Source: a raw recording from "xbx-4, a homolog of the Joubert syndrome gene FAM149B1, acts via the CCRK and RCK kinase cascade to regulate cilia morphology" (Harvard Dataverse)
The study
The authors film GFP-tagged XBX-4 in sensory cilia of live worms, wild type or mutant for dyf-18 (the worm CCRK kinase). The collection covers AWA, amphid and phasmid cilia and was made for kymographs and particle velocity measurements. It also includes recordings filed as not moving or discarded, so movement should not be assumed in any one file.

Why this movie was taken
It is one of the wild-type AWA recordings. AWA is an olfactory neuron whose cilia are in the head. Grey is XBX-4::GFP (488 nm), expressed from a gpa-4-derived promoter (promoter and tag order inferred from the file name); dendrites and autofluorescence may also appear. Single panel, single plane, 512 x 512 px, 0.133 µm per pixel; 215 frames, 0.301 s apart, 0 to 64.4 s. No stimulus is recorded; age, immobilisation and body orientation are unknown. Light smoothing, fixed contrast with gamma 0.5 (brightest spots may clip), no bleach correction. The stack was probably motion-aligned, so shifting black edges and whole-image jumps or rotations can be artefacts.

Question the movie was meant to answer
Where is XBX-4::GFP in wild-type AWA cilia, and does any of it move along them, in which direction and how fast?

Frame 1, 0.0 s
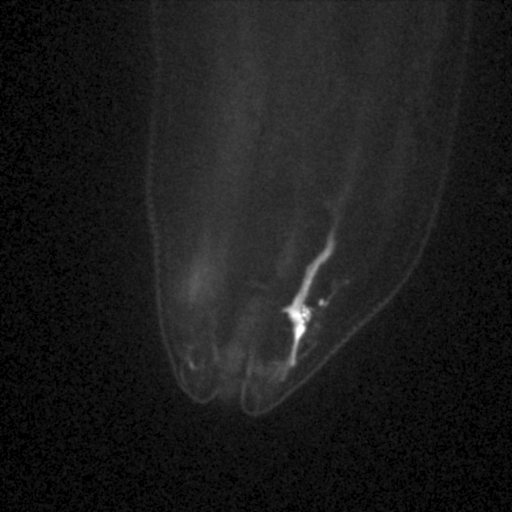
AWA is an olfactory neuron whose cell body lies farther back in the head. Its dendrite runs toward the nose and ends in a cilium, where its odour receptors are held. In other work, AWA cilia branch into fine filaments that stay enclosed by the amphid sheath glia and spread into the neighbouring lips (PMC3965213). Intraflagellar transport (IFT) builds and maintains worm cilia: kinesin-2 motors carry trains tipward and dynein-2 returns them. CCRK-family kinases such as DYF-18 help shape these cilia, so the experiment asks whether XBX-4 accumulates in the wild-type AWA cilium and whether it travels along it.

At this moment XBX-4::GFP is concentrated at the end of one AWA neuron. The dendrite, a thick process fading away from the nose, joins an intense, irregular swelling with small puncta on one side, probably the ciliary base and surrounding membrane. From there a bright, tapering shaft about 6 µm long extends toward the lips, and a much dimmer strand continues it for another 2 to 3 µm. In other work the whole AWA ciliary stalk was taken as about 2.5 µm (PMC11593760), so the bright shaft may include periciliary membrane as well as cilium. Faint beaded filaments beside it may be ciliary branches, though one extends backward, so its identity is uncertain. The brightest point, where the shaft begins, is slightly clipped. XBX-4 therefore appears in both dendrite and probable cilium, but one frame cannot show whether any of it is moving.

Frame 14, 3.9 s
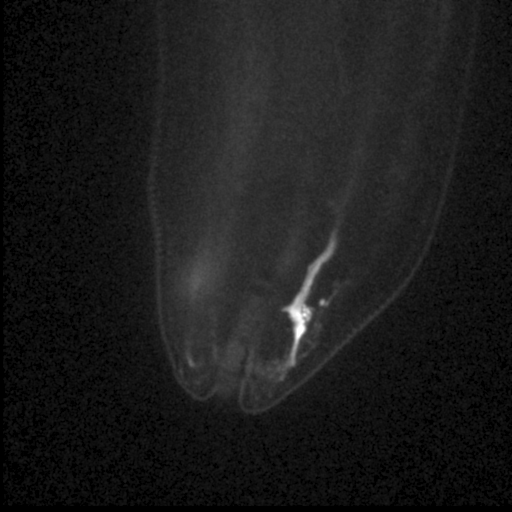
AWA's large XBX-4 pools hold steady over these four seconds: dendrite, basal swelling and shaft keep their shape and relative brightness. The bright punctum about 3 µm to the side of the swelling stays put too. In other worm cilia, IFT trains move at roughly 0.5 to 1.3 µm/s and would cover several micrometres in this time, so this punctum is not a continuously moving train. It is more likely a fixed varicosity, a branch crossing the focal plane, or protein held in membrane.

The faint filaments flicker from frame to frame because they are near the noise, but over a couple of seconds the mesh beside the shaft and the backward-running strand keep the same layout. The head outline slips by a few tenths of a micrometre relative to the neuron, so small tissue or focus movements add to the flicker. No bead can be followed along either process. In other work, IFT in AWA is seen in the primary stalk and only very rarely in the thin branches (PMC11593760), so quiet filaments are not surprising.

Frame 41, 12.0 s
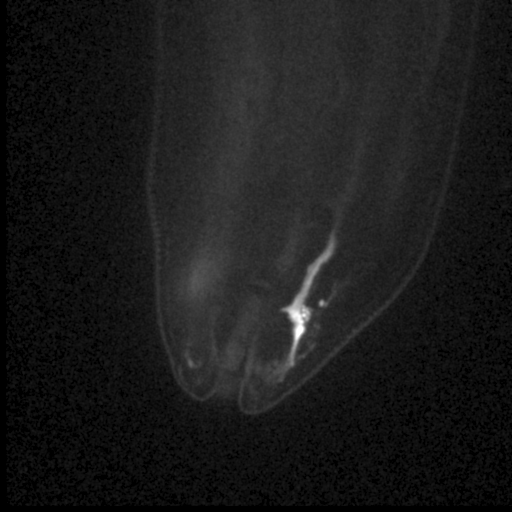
AWA keeps its XBX-4 distribution essentially unchanged through 12 s. The dendrite, basal swelling and shaft hold their outlines, and the small bright and dark patches on the side of the swelling persist, so they are probably stable membrane folds or compartments rather than passing cargo. A steady pool does not mean immobile protein: molecules could enter and leave at matching rates without changing the total.

The side punctum remains in place with a dimmer spot against it, and the two are joined to the thin backward strand. This favours varicosities or bends on a fine process over a free particle. Beside the shaft, the delicate mesh keeps its loop and crossbar, slightly brighter than at the start, without any bead advancing steadily toward the tip or base. The opposite lip's faint hook also keeps its shape. The flicker of these dim processes is mostly noise, so none of it counts as XBX-4 transport, though dim trains in the bright shaft could still be missed.

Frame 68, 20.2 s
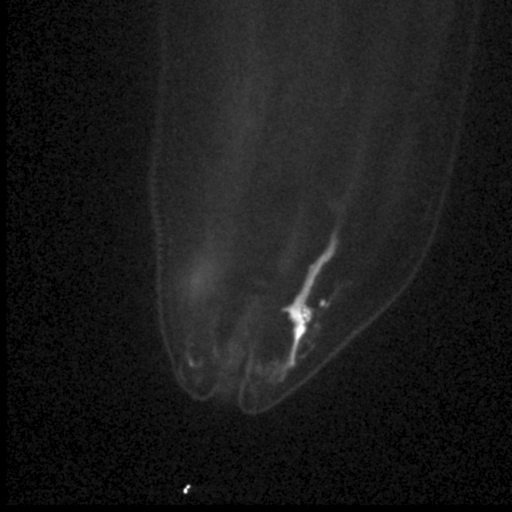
AWA still holds XBX-4 in the same places at 20 s. The dendrite, basal swelling and probable shaft keep their outlines. They have lost roughly 6 to 11% of their signal, and the surrounding tissue has faded by about 6%, so most of this is probably photobleaching rather than export. At typical IFT speeds a train would cross the 6 µm shaft in roughly 5 to 12 s, so there has been time for at least one full passage, yet no bright pulse redistributes the pool.

The fine loop beside the shaft and the paired punctum on its strand are where they were at the start. Thin processes that hold their shape this long fit standing branches with XBX-4 spread along them better than advancing cargo.

Across the head, a diffuse glow and a small hook in the lip persist, possibly the partner AWA's ending lying mostly out of focus. The bright pair beyond the nose is outside the worm and present for one frame only, so it cannot be counted as ciliary transport.

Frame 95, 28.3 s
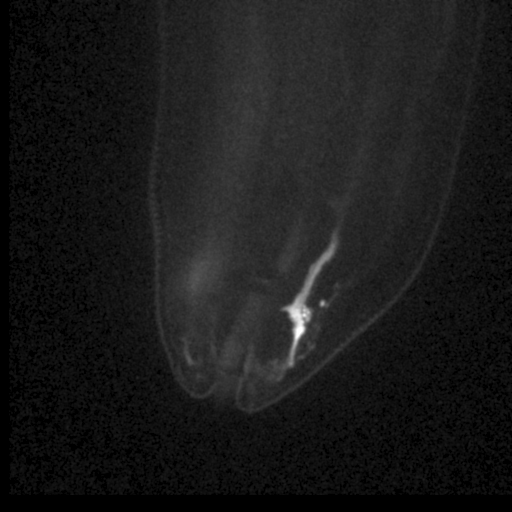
AWA keeps the layout of its main XBX-4 pools through 28 s: dendrite, patchy basal swelling and shaft keep their outlines while fading slowly along with the surrounding tissue. No brightening travels toward the tip or back to the base. If XBX-4 is entering and leaving this ending, the two flows are balanced closely enough to leave its distribution the same.

The fine processes hold their form too. Beside the shaft, the arc still curves toward the shaft's far end, with a short crossbar and a few fixed brighter spots. It probably marks a thin ciliary branch, although a true junction cannot be resolved. The backward strand keeps its fixed punctum and forked outer end. Spots that stay in place suggest local widenings or bends through the focal plane; paused cargo is possible, but none makes a traceable run.

The opposite lip's hook also keeps its curve while the lip slips by about 0.2 to 0.3 µm relative to AWA. Small head movement is therefore what visibly changes here, and directed XBX-4 transport is still not shown.

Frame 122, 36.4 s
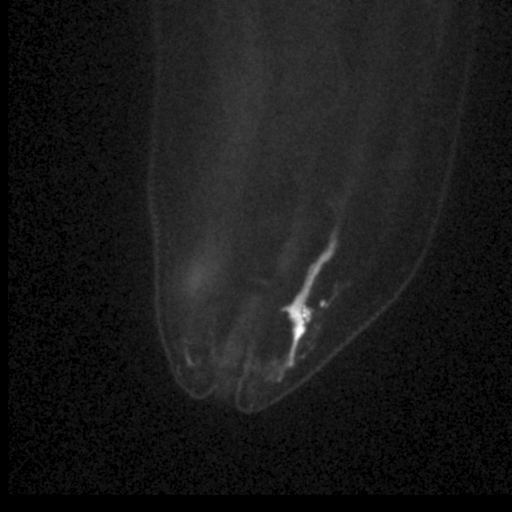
AWA's probable cilium keeps its thin, kinked continuation of about 2 to 3 µm beyond the bright shaft, running toward the lip. This strand has carried XBX-4::GFP since the recording began; it now stands out a little more because it is slightly brighter and the diffuse glow beside it slightly dimmer. It is therefore existing ciliary membrane or a distal branch, now perhaps better placed in the focal plane. Its end has not advanced, so this is not growth, and no pulse travels down the shaft into it.

The other fine processes do not change. The arc beside the shaft stays as bright as before, and the backward strand keeps its forked outer end and fixed punctum. The nose and the body wall behind it move by no more than about 0.3 µm relative to AWA. Dendrite, basal swelling and shaft keep their layout, so this interval adds no sign of directed transport.

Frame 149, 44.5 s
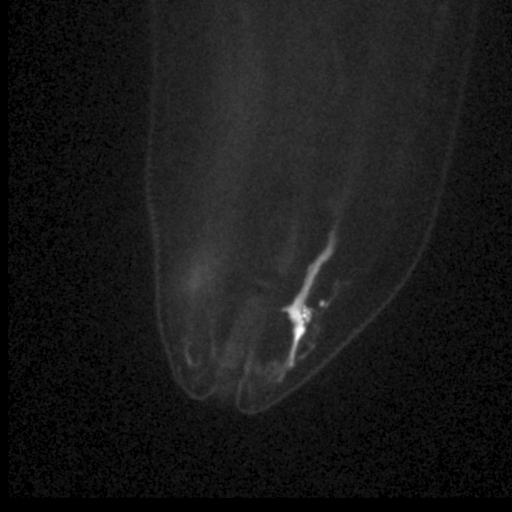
AWA keeps XBX-4::GFP in the short segment beyond the bright shaft, which has been lit for all 44 s and has not lengthened. A single IFT train at typical speeds would cross those 2 to 3 µm in about 2 to 6 s. The lasting signal therefore fits a stable distal membrane or branch holding XBX-4 better than one passing pulse, though a steady stream of small trains could look the same.

Beside the shaft, the arc with its crossbar is unchanged, and the backward strand still runs from its paired punctum to a forked end. In the opposite lip the hook keeps its curve. Fine processes this constant argue against remodelling on this timescale. Dendrite, basal swelling and shaft keep their layout, and no bead makes a directed run, so XBX-4 transport remains unproven.

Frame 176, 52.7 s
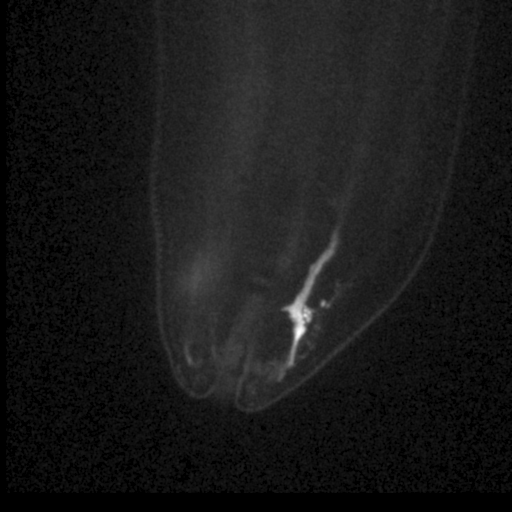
AWA still holds XBX-4::GFP in the same compartments at 52.7 s. The dendrite, patchy basal swelling and shaft keep their layout, and the short segment beyond the shaft remains lit without lengthening. This strengthens the case for existing distal membrane or a branch over one arriving IFT pulse, though balanced traffic of small trains could still supply it.

One fine process does change. The lower part of the arc beside the shaft dims by about a fifth from roughly 51 s, more than bleaching would take in a few seconds, while its loop and crossbar stay in place. The nose outline slips by about 0.1 to 0.2 µm over this interval, so the branch is probably leaving the sharpest focus, although loss of XBX-4 from it is not excluded. No bead keeps a heading toward tip or base, and the side punctum holds its position. Wild-type AWA therefore shows stable XBX-4 localisation here, with no directed run and no measurable speed.

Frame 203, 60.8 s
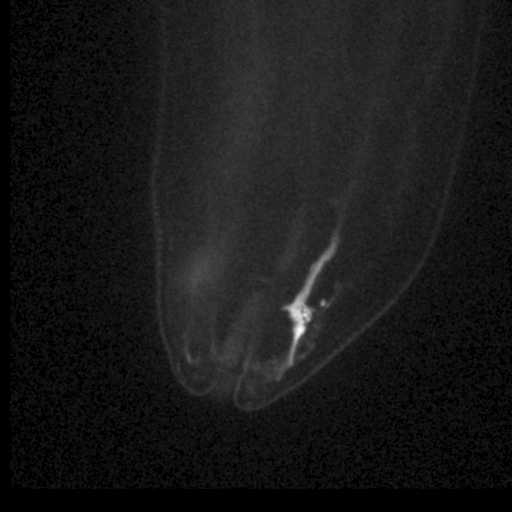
AWA keeps XBX-4::GFP in the same compartments through 60.8 s. The dendrite and basal swelling are now about a fifth dimmer than at the start and the shaft about a quarter. The surrounding tissue has lost nearly as much, so photobleaching, with perhaps a little defocus of the shaft, explains most of it. The segment beyond the shaft is still lit without lengthening, far longer than one typical IFT train would need to cross it. A resident pool remains the best reading, possibly replenished by trains too dim to see.

Beside the shaft, the dimmer arc keeps its loop and crossbar without any bead advancing. The side punctum keeps its fainter partner at the root of the strand, and the opposite lip's hook keeps its curve while that lip slips another 0.3 to 0.4 µm relative to AWA. The head is thus moving slightly around a neuron whose fine structure is constant. XBX-4's localisation is stable here, but its direction and speed of movement remain unmeasured.

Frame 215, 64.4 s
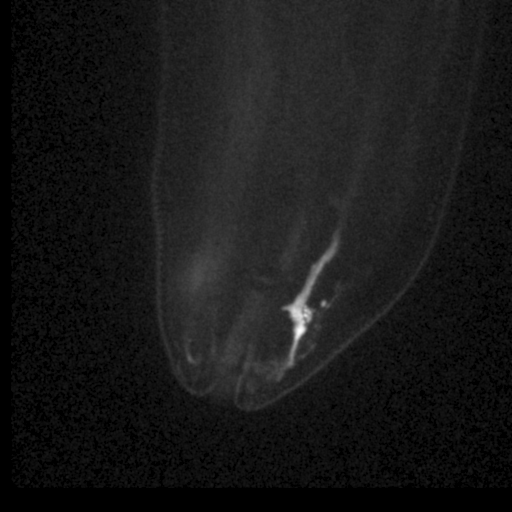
AWA ends the recording with XBX-4::GFP still in its dendrite, basal swelling and probable shaft. All keep their layout after 64 s and have lost about a fifth to a quarter of their signal, mostly in step with bleaching of the surrounding tissue. The segment beyond the shaft remains as distinct as it was a few seconds ago, and no pulse is seen returning along the shaft.

Beside the shaft, the arc keeps its shape. The backward strand is fainter than bleaching alone explains, so it is probably sitting slightly out of focus, while its punctum stays in place. The opposite lip's hook is unchanged in form.

In this wild-type AWA, a large, persistent XBX-4 pool is therefore supported. Traced over the whole recording, neither dendrite nor shaft contains a run toward tip or base. One moving spot at a typical IFT speed, about a tenth as bright as the shaft around it, should have stood out. Absence of visible runs still does not show absence of IFT: dimmer or closely spaced trains would merge into the pool, and balanced exchange would leave it looking steady. Photobleaching the shaft would test this.

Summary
AWA senses odours through a branched cilium at the end of its dendrite, and in other work IFT motors supply worm cilia. In this wild-type neuron, XBX-4::GFP fills the distal dendrite, a patchy swelling (probably the ciliary base and surrounding membrane) and a bright shaft about 6 µm long. All three keep their layout from 0 to 64.4 s. They fade by about a fifth to a quarter, and the surrounding tissue fades nearly as much, so most of the loss is probably photobleaching.

A thin 2 to 3 µm continuation toward the lip is present from the first frame to the last and does not lengthen. It stands out slightly more from the glow beside it after about 36 s. This fits existing ciliary membrane or a branch rather than growth or an arriving IFT pulse.

Beside the shaft, a fine arc with a crossbar, and a backward strand with a fixed punctum, hold their form throughout. Their flicker from frame to frame is mostly noise. The arc's lower part dims by about a fifth after 51 s and the strand fades more than bleaching explains, probably through focus, because the nose outline slips by about 1 µm relative to AWA over the recording. Balanced exchange of XBX-4 could still maintain the steady pools.

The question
The movie answers this partly. Localisation is clear at the level of compartments: frames from 0 to 64.4 s show XBX-4::GFP in the dendrite, the basal swelling, the probable ciliary shaft and its distal continuation. The exact base and branch boundaries are uncertain without a ciliary marker. In other work the AWA stalk was taken as about 2.5 µm (PMC11593760), so part of the bright shaft may be periciliary.

Movement was not detected, so there is no direction or speed to give. Kymographs of all 215 frames along dendrite, swelling, shaft and continuation show no directional runs beyond chance. In dendrite and shaft, a single spot moving at 0.7 µm/s with a tenth of the local brightness would have been found; dimmer or crowded trains would not. The brightest point at the start of the shaft is clipped for most of the recording, so it is less informative. In other work IFT in AWA is seen in the primary stalk and only very rarely in the thin branches (PMC11593760), so the quiet side filaments say little. Immobility should not be concluded.

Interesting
1. The basal swelling keeps small bright and dark patches on one side throughout. They could be membrane folds, vesicles or XBX-4-poor spaces beside the base. I am confident they persist, but not of their identity. Co-imaging transition-zone and membrane markers, or correlative electron microscopy, would test this.

2. A thin, fork-ended strand runs backward beside the dendrite from a fixed punctum with a dimmer partner. It could be a recurved ciliary branch, another cell's process, or a branch of the periciliary membrane. In other work, branches of that last kind form at the AWA base when IFT is lost (PMC11593760) and in tub-1 mutants (PMC6624019), so one in a wild-type worm would be notable. The punctum's fixed position is clear, but the strand's origin is uncertain. Volume imaging with AWA membrane and axoneme markers would trace it, and photobleaching the punctum would show whether XBX-4 exchanges there.

3. The opposite lip holds a much dimmer hook that keeps its shape and moves with the lip. It may be the partner AWA's ending in another plane; in electron microscopy AWA branches spread into the lips next to the lateral ones (PMC3965213). Unequal XBX-4 levels are possible, but I favour focus. A z-stack of both endings, repeated across animals, would separate these explanations.

